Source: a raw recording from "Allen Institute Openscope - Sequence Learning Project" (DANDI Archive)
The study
Head-fixed mice passively watch three 2 s greyscale natural movie clips (A, B, C) while two-photon microscopy images four visual cortical areas at two depths each. Random-order sessions come before and after training sessions with the fixed sequence A-B-C. The study asks whether cortical neurons come to predict a learned sequence, and whether this is common to several areas.

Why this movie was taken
It is one excerpt of many, not chosen for its content: a training session, A-B-C repeats 199-209 of 500, 20 min in, after 2 earlier training sessions on record. Awake male mouse 683238, 102 days old, Cux2-CreERT2;Camk2a-tTA;Ai93(TITL-GCaMP6f); primary visual cortex (V1), 273 µm deep. GCaMP6f in upper-layer excitatory neurons brightens when a cell fires. Left: fluorescence, fixed contrast. Right: dF/F against each pixel's median in this clip, 0% (black) to +33% (white), with more smoothing and dim pixels damped; flickering speckle is noise. 142 frames over 59.32 s, about 0.42 s apart, each averaging 4 raw frames; pixels 1.21 µm. Motion-corrected by the authors; bleaching not corrected. Clips run back to back: C starts at 0.8 s, A 2.8, B 4.8, C 6.8, and so on about every 2 s. Recorded running speed is 0 throughout. The picture may be rotated or mirrored.

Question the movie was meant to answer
Which cells, if any, change brightness during the repeated sequence, when, and is there any relation to the clips?

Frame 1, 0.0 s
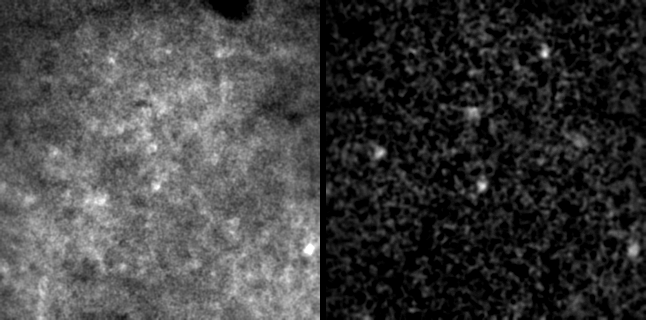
Layer 2/3 excitatory neurons of V1 receive visual input from thalamus via layer 4, local recurrent input and feedback from higher areas. Their spikes open voltage-gated calcium channels, and GCaMP6f brightens as it binds the calcium entering the cell. It rises quickly but takes a few tenths of a second or longer to fade, so at 0.42 s per frame a short burst should appear as one to a few bright frames. In other V1 recordings, natural movies drive sparse firing: each cell prefers particular features, and most are quiet at any moment. After two training sessions, the test is whether cells fire at the same point in every A-B-C cycle. Such locking alone could be a plain visual response; prediction would need comparison with the random-order sessions.

Now, late in clip B, a small minority of cells is active. Five compact, roughly soma-sized spots stand above their own medians, including one beside the right edge that is also the brightest cell in raw fluorescence, and a fainter patch lies right of centre. The rest is diffuse, probably neuropil and dim resting somata, while the sharp dark gap at the top is probably a blood vessel. One frame cannot tie these cells to B; firing before the excerpt began could also have left this calcium.

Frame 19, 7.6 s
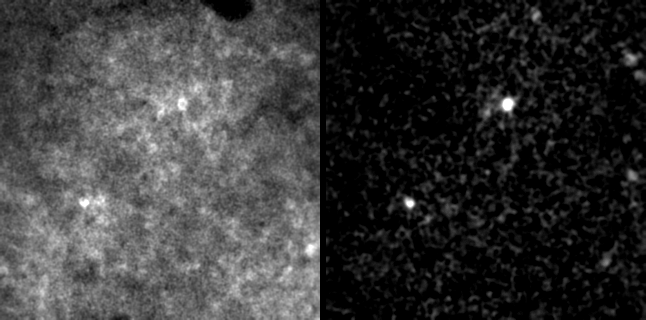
V1's active set turns over as the clips change, but several neurons already return at the same sequence point. Early in the first C, a cell in the upper centre fired strongly; its close neighbour began more weakly and was just as bright by 0.9 s into C. By late C the first was a trace and the neighbour silent, as expected when calcium is cleared after a burst. About 0.8 s into the next C the neighbour is again intensely bright, its ring shape fitting GCaMP excluded from the nucleus, while its partner is quiet. A cell at the upper right edge lit near both B-to-C changes, and a right-hand cell fired late in both B clips. A left-side cell is bright now but was not in the first C.

In between, five cells lit up 0.6 s into A, three of them on the lower left and one near the lower edge. Almost none was active at B onset, and one at the left edge fired from mid to late B. Shared feature drive with variable gain could explain the repeats, but two cycles cannot exclude chance. The right-edge cell stays bright without a rise, suggesting high resting fluorescence.

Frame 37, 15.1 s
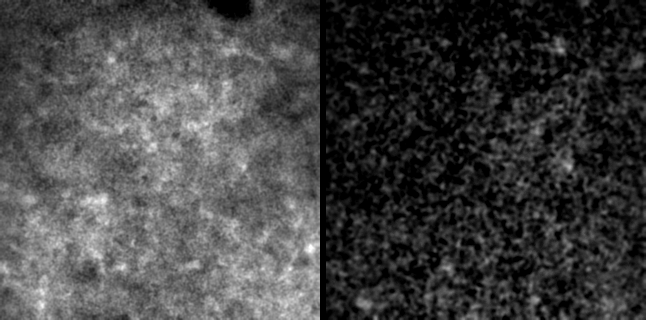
V1 keeps drawing on new, small sets of neurons, yet a few return at their own moments. The ring-shaped neuron bright in the last C had faded by late C, when a different cell to its left glowed, and neither it nor its partner fired in the third C. Two other neurons were strongly active about 1.1 s into that C, and the lower-left one of them had fired weakly 1.2 s into the C before. In A, the lower-edge neuron that lit 0.6 s into the previous A fired again, strongest 0.9 s in. The left-side neuron active late in B as the excerpt began was strong again 1.4 s into the third B, but weak in the B between. Late A and early B each showed other modest cells. Feature drive with variable gain explains such repeats better than spontaneous firing alone, although two or three cycles are few.

Now, 0.3 s into A, bright somata are nearly absent, yet signal rises diffusely, mostly toward the right and below. This is probably shared activity in neuropil axons and dendrites, driven by A's onset or by arousal. It also peaked at the first A onset, though hardly at the second. Later A onsets can separate these.

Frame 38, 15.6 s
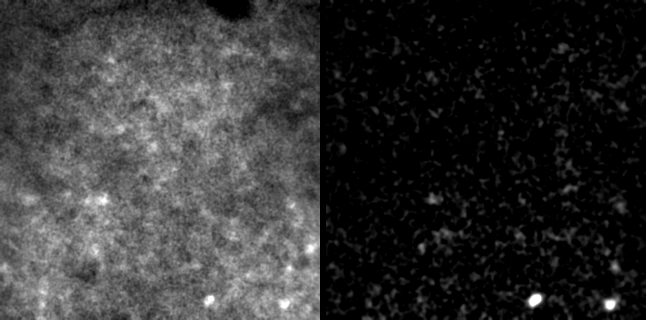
Two neurons near the lower-right edge now carry a large calcium load, about 0.8 s into A. Neither stood out clearly one frame earlier, and both now saturate the dF/F scale and show plainly in raw fluorescence. So fast a rise fits near-coincident bursts of spikes, probably from shared visual or recurrent drive, although 0.42 s frames cannot show which cell fired first. The left-hand neuron fired at nearly this point in both earlier A clips, and this is its strongest response so far, so a feature early in A probably drives it. Its right-hand partner was quiet in both, so its firing is not yet tied to A.

Meanwhile the diffuse signal has collapsed, from about 3% above its median to about 1% below, so it did not last through A. Brief neuropil activity cleared from GCaMP6f could explain this. A thin dark line, perhaps a vessel, looks clearer at the upper left, but the resting structure otherwise keeps its usual pattern, so a focal shift has little support. The two somata also rose against the falling background, which favours real firing; a gradual fade over the next frames would confirm it.

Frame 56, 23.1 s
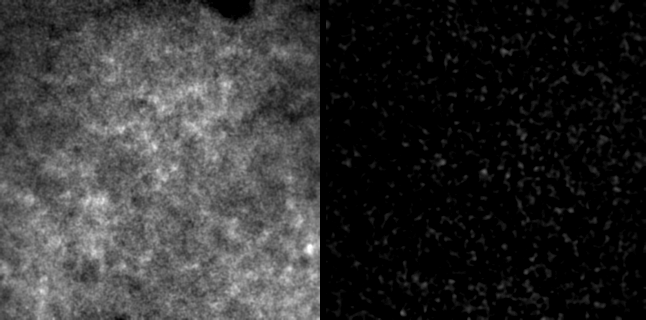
V1 now ties one neuron more firmly to a moment in A. The lower-edge neuron has fired in its fourth A running, strongly 0.7 s in and fading by 1.1 s, while the partner that joined it last time stayed silent. A centre-left neuron is a second candidate: it saturated 1.6 s into the previous A, carried calcium into B, and lit again 1.5 s into this A. Feature drive with variable gain fits both; for the second cell, two cycles cannot exclude chance.

Another lower-right neuron argues against simple one-clip preference: it was active from mid A to the A-to-B change, weak in B, and strong in the first half of C. Different cells filled late C.

Diffuse signal rose again as A began, then sank to about 4% below its median 1.0-1.4 s into A. A dip in mid or late A has now followed all four A onsets, which favours reduced neuropil drive by A's content, although an arousal change linked to the clips remains possible. Now, 0.3 s into B, no soma stands out, perhaps because responses to B have not yet developed.

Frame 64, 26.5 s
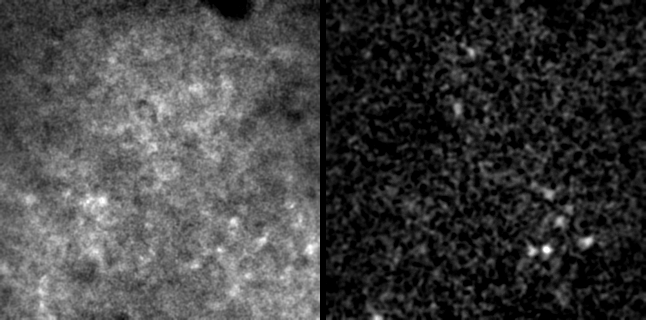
Late in C, V1 recruits a local group of neurons in the lower right. Two were faintly active 1.3 s into the clip. By 1.7 s both are stronger and at least three neighbours have joined, probably through shared feature drive amplified by recurrent excitation. One of them also fired strongly 1.4 s into the previous C, and another faintly late in the C before that, so some may prefer late-C features; their joint recruitment is new. Anticipation of A is possible but untested.

Before this, activity passed through scattered cells: one 0.8 s into B, the upper right-edge cell from late B to C onset, as at two earlier B-to-C changes, and a lower-edge cell at C onset that had also fired across the first B-to-C change. About 0.4 s into C, a thin curved process flared together with the upper-centre soma that was strongest in the first C, after a faint trace at C onset; both were gone by 1.3 s. The process is probably a dendrite carrying a calcium transient, possibly from backpropagating spikes or a local dendritic spike. No visible link proves it belongs to that soma.

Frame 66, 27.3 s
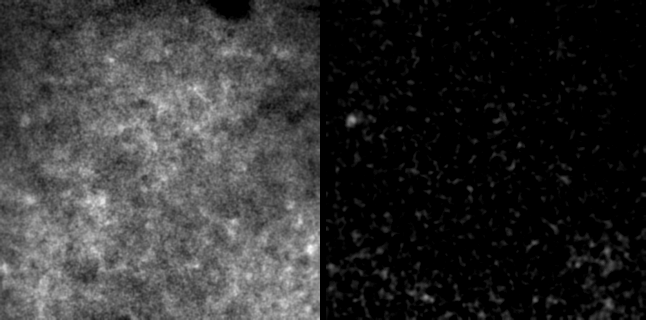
The late-C group has fallen silent rather than carrying into A. All five lower-right cells were near baseline about 0.1 s after A began, so nothing here shows lasting recruitment across the clip change. GCaMP6f can lose a brief response this quickly, though strong bursts usually leave a tail, so the group probably fired few spikes. Resting structure has not changed, which gives no support to a focal shift having produced the group.

Now, 0.5 s into A, V1's diffuse signal has dropped below its median almost everywhere except the lower corners, having still been about 2% above it at A onset. This repeats the course seen in earlier A clips, raised near onset and falling within a second, so shared neuropil activity linked to A is likely, with arousal not excluded.

One left-side neuron brightened against this fall, from faint at A onset to clear now; it was also bright 0.2 s into the previous A. The lower-edge neuron that fired in four successive A clips shows only a trace, and its right-hand partner is faint.

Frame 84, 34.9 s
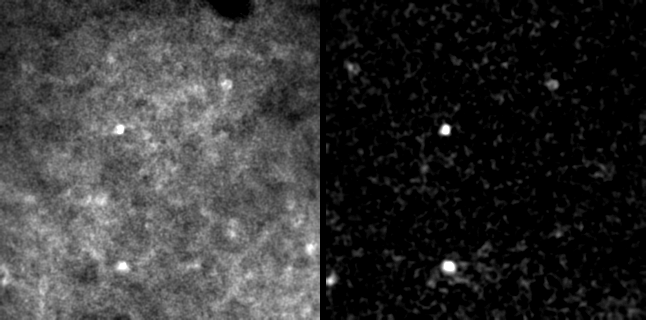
V1 now yields its clearest firing locked to the sequence. The centre-left neuron saturated 1.4 s into the last A, faded through early B and stayed quiet through C; it saturated again from 1.3 s into this A and is still bright 0.1 s into B. Counting the two A clips before, it has fired in four successive cycles about 5.9 s apart, close to the 6 s cycle. A feature late in A probably drives it, and the calcium at B onset is carried over. In a fixed order, learned anticipation of B cannot be separated from this.

An upper-right and a lower-right neuron fired with it 1.3 s into this A, as both had three cycles earlier, and the lower-edge neuron responded modestly at 0.9 s. The lower-left C neuron fired strongly 1.2 s into C. Others took separate turns: an upper-left cell stayed bright from 0.6 s into B to early C, suggesting repeated firing, and one beside the vessel fired late in C. The curved process flared as C ended without its earlier companion soma, so the two need not share a cell.

Diffuse signal again rose in C and was low by late A, which favours clip-driven neuropil over slow arousal.

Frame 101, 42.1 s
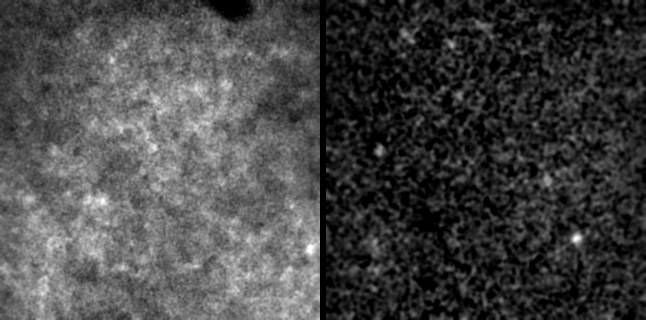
V1's centre-left neuron has now answered late A in five successive cycles. It lost its calcium signal by mid-B, stayed quiet through C, then saturated again 1.6 s into the next A. Quick clearance explains why only a trace remained at B onset. The upper-right and lower-right neurons that joined it in the last A fired again 1.2 s into this one, and the lower-edge neuron lit modestly at 0.7 s, so different neurons mark different moments of A. A left-side neuron rose modestly 1.4 s into one B and now again, 1.3 s into the next; it fired strongly near this point in two earlier B clips and weakly or not at all in the others. Late-B features with variable gain could drive it.

In C, the lower-left C neuron fired 1.1 s in. Late in C, a lower-right neuron from the earlier late-C group fired strongly; only a trace remained 0.7 s into A, fitting GCaMP6f clearance after a burst. The bright spot there now lies about 12 µm away, so probably a neighbour.

Diffuse signal is now well above its level at nearly the same point in the last B. Clip content alone therefore does not set it; arousal probably contributes.

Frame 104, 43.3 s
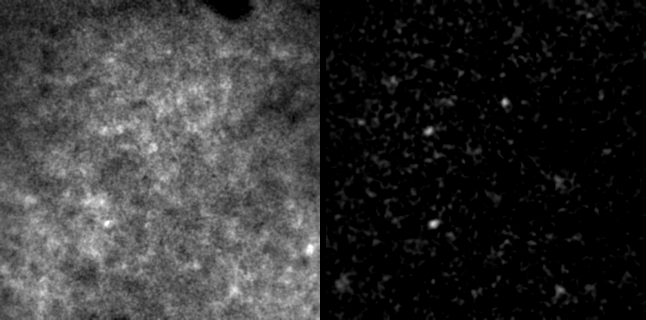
Late in B, V1 neurons fire in a brief cluster that then breaks up across the change to C. About 1.7 s into B, a centre-left and a lower-left neuron rose to saturation from near baseline, and the lower-right neuron already active one frame earlier joined them. The centre-left one had saturated at nearly the same point two cycles before, so late-B features may drive it intermittently. A thin curved process lit up beside its soma and was gone one frame later, probably a dendrite carrying calcium from backpropagating spikes.

The left-side B neuron also strengthened, then faded by C onset, in keeping with its late-B firing in earlier cycles.

Decay differed between cells: the lower-left one faded first, while the centre-left one stayed strong into C and is now a trace, perhaps from a longer burst. A right-hand neuron lit at C onset only, as it had at a C onset three cycles before.

Now, 0.5 s into C, diffuse signal has collapsed, so raised neuropil activity is not a fixed feature of C. Two neurons brightened against this fall, which favours real firing. The upper-centre one is the ring-shaped cell that fired at this point in the first two C clips, after at most weak responses in between.

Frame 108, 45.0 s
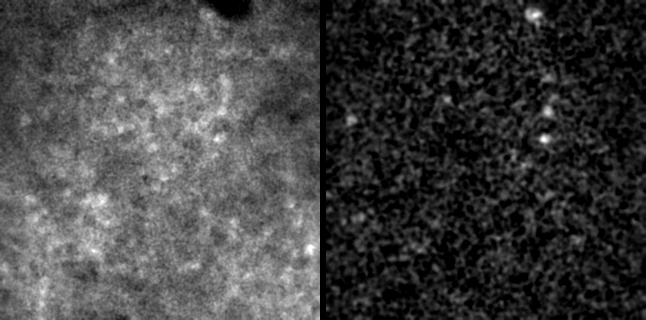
V1 falls almost silent in mid-C, then recruits a new sparse set that keeps changing across the switch to A. The upper-centre neuron lost its signal within one frame and activity on the left fell to traces, one of them from the lower-left neuron that usually fires about 1 s into C. No clear soma was active 1.4 s into C.

At 1.8 s, a neuron beside the vessel and another right of centre saturated together. About 0.2 s into A, the vessel-side cell is fading and the other is nearly gone, fitting a longer or stronger burst in the first. The same vessel-side neuron fired late in C two cycles earlier, and the other belonged to an earlier late-C group, so late-C features may drive both, although neither was active in the C between.

Two right-hand neurons now appear, with fainter signal above them, perhaps from a process. A's onset or late C could have driven them.

Diffuse signal recovered through late C into A, before A could have caused it. Clip-driven neuropil and arousal remain possible.

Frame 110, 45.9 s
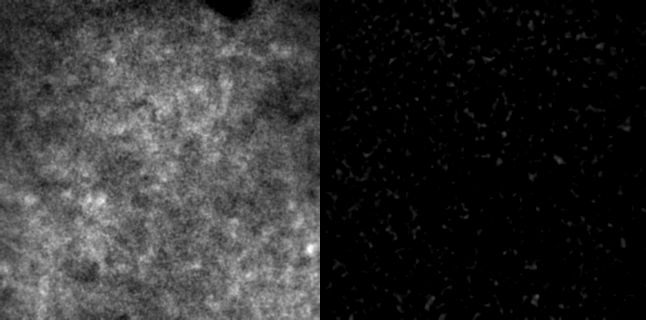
V1 drops into its quietest state of this stretch by 1.1 s into A, and the clip's opening firing does not carry on. The two right-hand neurons and the vessel-side cell had lost their signal by 0.6 s, fitting short bursts cleared from GCaMP6f, though the falling background would speed their apparent loss. Only weak new spots appeared then, the clearest just below that pair, and it is now barely a trace. No soma stands out. The lower-edge neuron skips this A, its second clear miss in eight A clips, and its right-hand partner was only faint at 0.6 s. Such skips do not rule out feature drive: in other mouse V1 recordings, firing episodes in a repeated natural movie keep their timing while their strength varies [PMC8397750].

Diffuse signal fell in two steps, to about 3% below its median. Low signal in mid or late A has recurred in nearly every cycle. Reduced neuropil drive by A's content could explain it, since V1 neuropil answers visual stimuli more reliably than neighbouring somata do [PMC5519560], but a stimulus-linked change in arousal could repeat too.

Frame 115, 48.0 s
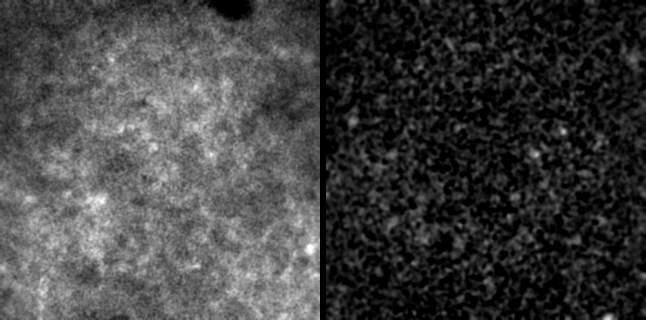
V1 comes out of its quiet state before B begins, then passes activity through brief, separate neurons. Diffuse signal bottomed out 1.5 s into A, began rising at 1.9 s and kept climbing through B. B therefore cannot have started the recovery, though it may have sustained it; late-A drive and arousal remain possible.

A vessel-side spot and a lower-right neuron appeared 0.3 s into B; the vessel-side one had also lit at the start of some earlier B clips. An upper-left and a bottom-edge neuron followed at 0.7 s, both visible in raw fluorescence. Most have now faded while the background still rises, which fits short bursts cleared from GCaMP6f. At 1.2 s, two small spots right of centre and a modest left-side one have appeared. The left-side one lies about 50 µm from the left-side B neuron, so it is a different cell, one that has also fired early in several A clips; the B neuron itself gives no clear response.

The centre-left neuron did not fire in late A, ending its run of five cycles. Its drive may have weakened, as expected if response gain varies while the preferred moment stays the same.

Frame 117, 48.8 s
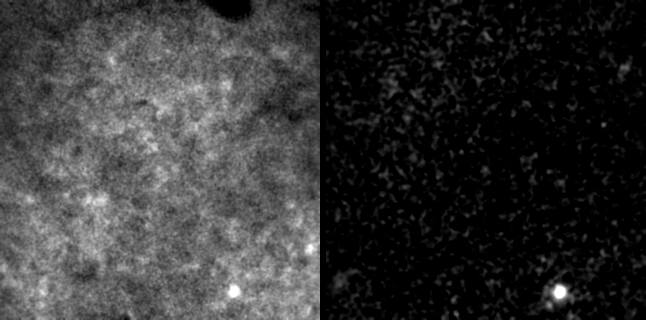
One V1 neuron near the lower edge takes on a very large calcium load as B gives way to C, while nearly everything around it quiets. It showed no clear signal 1.6 s into B, yet one frame later saturates dF/F and is the brightest soma in raw fluorescence, which fits a dense burst of spikes. The same neuron fired at three earlier B-to-C changes and weakly at another, while staying quiet at the rest, so features at the end of B probably drive it with variable gain. Anticipation of C is possible but cannot be told apart in a fixed order.

One of the two spots right of centre persisted late in B and a new one joined it; both are now gone. The modest left-side spot also vanished.

Diffuse signal collapsed within one frame, as around the previous B-to-C change. Clip-linked loss of neuropil drive gains some support, and the unchanged resting structure gives none to a sudden focal shift. The neuron's rise against this fall favours real firing.

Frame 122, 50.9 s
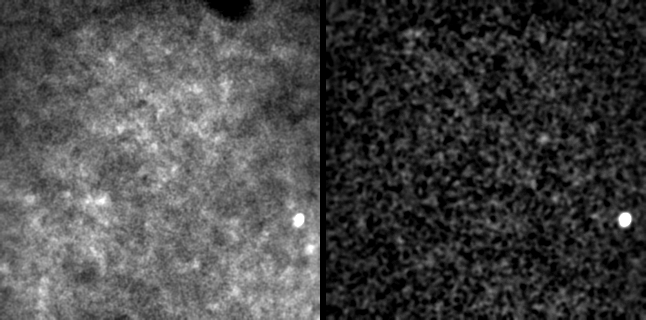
V1 hands activity from one small set of neurons to the next through C, then holds it in one strongly firing cell as A begins. The lower-edge neuron dimmed to a weak signal by 0.4 s and a trace by 0.8 s, fitting a brief burst cleared from GCaMP6f. By 0.8 s the centre-left neuron that marked late A in five earlier cycles had saturated, far from its usual moment, so its firing is not exclusive to A; a shared feature in C or spontaneous firing could explain this. A two-lobed right-hand patch, faint one frame earlier, had also brightened; it may be two touching cells. Both signals were nearly gone by 1.3 s.

A different neuron near the right edge then saturated at 1.3 s, strengthened at 1.7 s and remains saturated 0.1 s into A. This longer load suggests repeated firing. Faint lines beside and below it at 1.7 s are probably calcium-filled dendrites. Late-C features could drive it, but it gave no response in earlier late-C periods. One neuron of the earlier lower-right late-C group also fired modestly at 1.7 s, as in several late-C periods before.

Diffuse signal was lowest near 0.8 s and rose before A began, repeating the previous late-C recovery. Clip-driven neuropil gains some support, though arousal remains possible.

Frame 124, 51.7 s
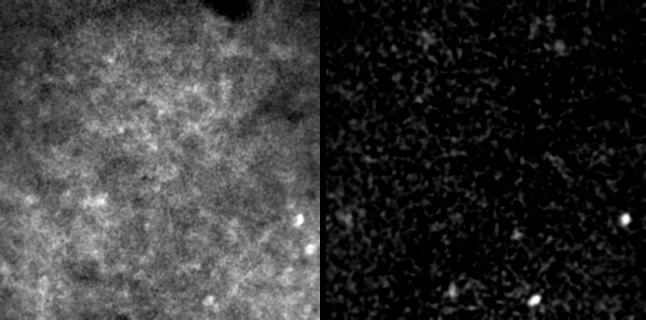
V1 pares activity down to two strongly loaded neurons by 0.9 s into A. The right-edge neuron's dF/F patch has shrunk since late C, suggesting that its firing has stopped or slowed and calcium is clearing slowly after the long load. The lower-edge A neuron follows the opposite course: faint at 0.5 s, it now saturates dF/F and shows in raw fluorescence, fitting a burst. After missing the previous A, it has again fired at its usual moment, now in seven of nine A clips. This fits a feature early in A that drives it with variable gain rather than chance.

Several scattered spots also appeared weakly at 0.5 s. Most have faded, though a dim one left of the lower-edge neuron persists.

Diffuse signal again fell stepwise, from well above its median late in C to about the median now, strengthening its link to early A. Resting structure keeps its usual pattern, so reduced neuropil drive is more likely than a repeatable focal shift. The lower-edge neuron's rise against this fall favours real firing.

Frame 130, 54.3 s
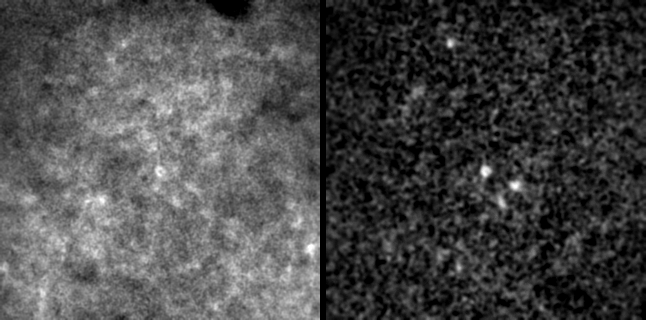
V1 passes through another near-silent late A, then rebuilds sparse activity during B. The lower-edge neuron was nearly gone by 1.4 s into A, fitting a brief burst, while two upper-right neurons saturated against the falling background, which favours real firing. One of them, and a lower-right neuron that lit with it, had fired together at this point in three earlier A clips. By 1.8 s only a trace of one cell remained, and the centre-left late-A neuron was silent again.

A vessel-side spot flared 0.2 s into B and had faded by 0.6 s. It lit at the same place at the start of the previous B and some earlier ones, so early-B features may drive it, although vessel-edge movement could mimic it. An upper-left neuron followed at 1.1 s and persists; it also fired strongly in mid-B near the start of the excerpt. Now, 1.5 s into B, two central neurons are strongly loaded, one ring-shaped in raw fluorescence, with a weaker elongated neighbour, perhaps through shared drive. The ring-shaped one also lit late in the previous B. The left-side B neuron gives no clear response.

Diffuse signal again climbs through B, strengthening its cycle-linked pattern. This time the rise became visible only after B began, so B could contribute, alongside late-A drive or arousal.

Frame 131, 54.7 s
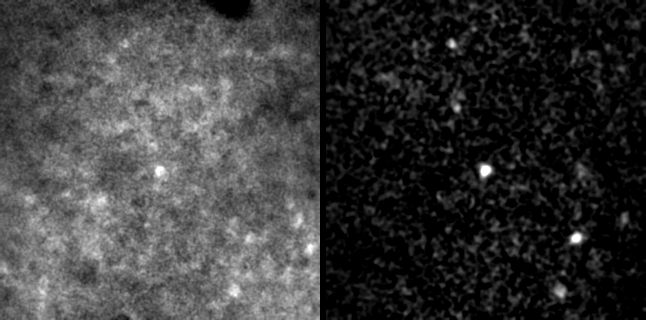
V1 reshuffles its active set just before B gives way to C. The ring-shaped central neuron strengthens to saturation, while its strongly loaded partner and their elongated neighbour lose their signals within one frame, fitting brief bursts. The lower-right neuron that joined the late-B cluster two cycles earlier saturates again from no clear signal. Near the lower edge, the neuron that saturated at the last B-to-C change appears modestly in dF/F and clearly in raw fluorescence; it has now fired at several such changes, with varying strength, so late-B features probably drive it. The upper-left neuron persists.

Diffuse signal drops within one frame from about 5% to 1% above its median 1.9 s into B, a third fall around this clip change, though shallower than the last two. C has not started, so its onset cannot be the cause; late-B content remains possible. The ring filling in fits a heavier calcium load, and the resting structure stays within its usual range, so a focal shift is not needed to explain these changes.

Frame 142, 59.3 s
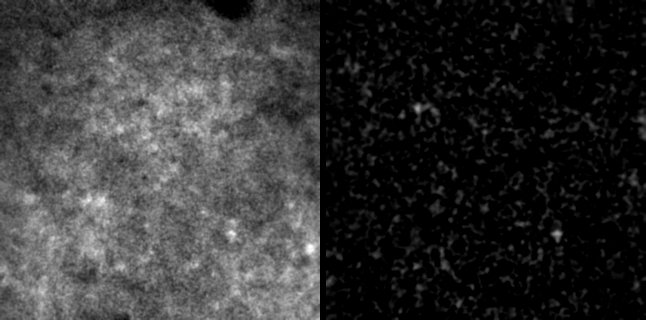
V1 recruits a sparse set in C made largely of neurons used at this point before, then goes nearly silent except for one strong mid-to-late-A burst. About 0.7 s into C the cells active late in B have been replaced by two strongly loaded upper neurons, one of them the early-C cell of the first cycle, and two weaker ones on the left. By 1.1 s the lower-left C neuron and a bottom neuron are saturated; both had faded by 1.6 s. The upper-left cell left a trace until 0.4 s into A. The curved process lit again late in C while no soma beside it did.

The lower-edge A neuron responds modestly 0.8 s into A, its eighth response in ten A clips. The lower-right neuron seen near 1.2 s into several A clips then saturates from 1.3 s and is now a trace, 0.5 s into B.

Diffuse signal was raised early in C and fell before A, opposite to the previous two late-C recoveries, so clip content does not set it alone and arousal probably contributes. At the excerpt's end, several neurons have kept a preferred moment in the sequence while skipping some cycles. This supports visual feature drive with variable gain; prediction remains untested here.

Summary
In V1 layer 2/3, excitatory neurons combine visual, local recurrent and feedback input. Their spikes admit calcium, and GCaMP6f reports it as brightening that outlasts the spikes. In this movie, most neurons stayed quiet while small, changing sets fired, usually fading within one to three frames. Many sites flared only once, but several neurons returned again and again at one point of the 6 s sequence. A lower-edge neuron lit early in A, a centre-left neuron late in A from 16.4 to 40.4 s, and a lower-left neuron about 1 s into C. A late-B cluster at 42.5 s broke up into C by 43.3 s. The largest loads included a lower-edge neuron at the B-to-C change at 48.8 s and a right-edge neuron saturated from 50.1 s into the next A, probably through repeated firing. Diffuse signal, probably neuropil, also followed the cycle in part, lowest in mid to late A. At 59.3 s, only weak traces remained.

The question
Yes: scattered neurons change brightness briefly, and a clear part of their firing is tied to the clips. The lower-edge A neuron fired 0.5-0.9 s into A in eight of ten A clips (3.4, 9.7, 15.6, 21.5, 33.7, 39.5, 51.7, 57.6 s). The lower-left C neuron fired in at least seven of ten C clips (8.0, 13.9, 19.8, 32.0, 37.9, 43.8, 56.0 s). A lower-right neuron fired near 1.2 s into A six times, and another lower-edge neuron at about half the B-to-C changes. The centre-left neuron marked late A five times running, then fired once in C instead (49.6 s). About 50 of 140 active sites flared more than once; 78% of the intervals between their flares fell within 0.65 s of a whole number of cycles, against 22% expected by chance and 20-23% in two random-order recordings from other areas, one in this mouse. Visual feature drive explains this. Prediction is untested, because in a fixed order a response to one clip and anticipation of the next look alike; comparing these same cells in random-order sessions is needed.

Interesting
1. Neurons kept their moment but not their strength: the lower-edge A neuron ranged from saturation to silence. Other V1 recordings of repeated movies also show firing episodes with stable timing and variable gain [PMC8397750]. Members of the lower-right group at 26.5 s likewise returned singly in other late-C periods. Confidence is high for locking, low on the source of the gain changes. All 500 cycles with pupil size would test arousal.

2. Diffuse signal tended to be high near A onset and in late B and about 2% below its median in mid to late A, with running speed at 0. It changed more where resting fluorescence was higher, unlike leaked light, and resting structure gave no sign of a focal shift. V1 neuropil responds reliably to visual stimuli [PMC5519560]. Confidence is moderate for clip-linked neuropil; clip-linked arousal or blood-flow changes could contribute. A calcium-insensitive red marker and pupil size would test this.

3. Thin processes brightened beside somata at 42.5 and faintly at 50.5 s. Another flared with a soma at 25.2 s, but again at 32.8 and 56.8 s without it, so it may belong to an unseen cell or fire locally. Confidence is high that it is a neurite, low on ownership. Faster multi-plane imaging of sparsely labelled cells could trace it and show whether dendrites ever light up alone.

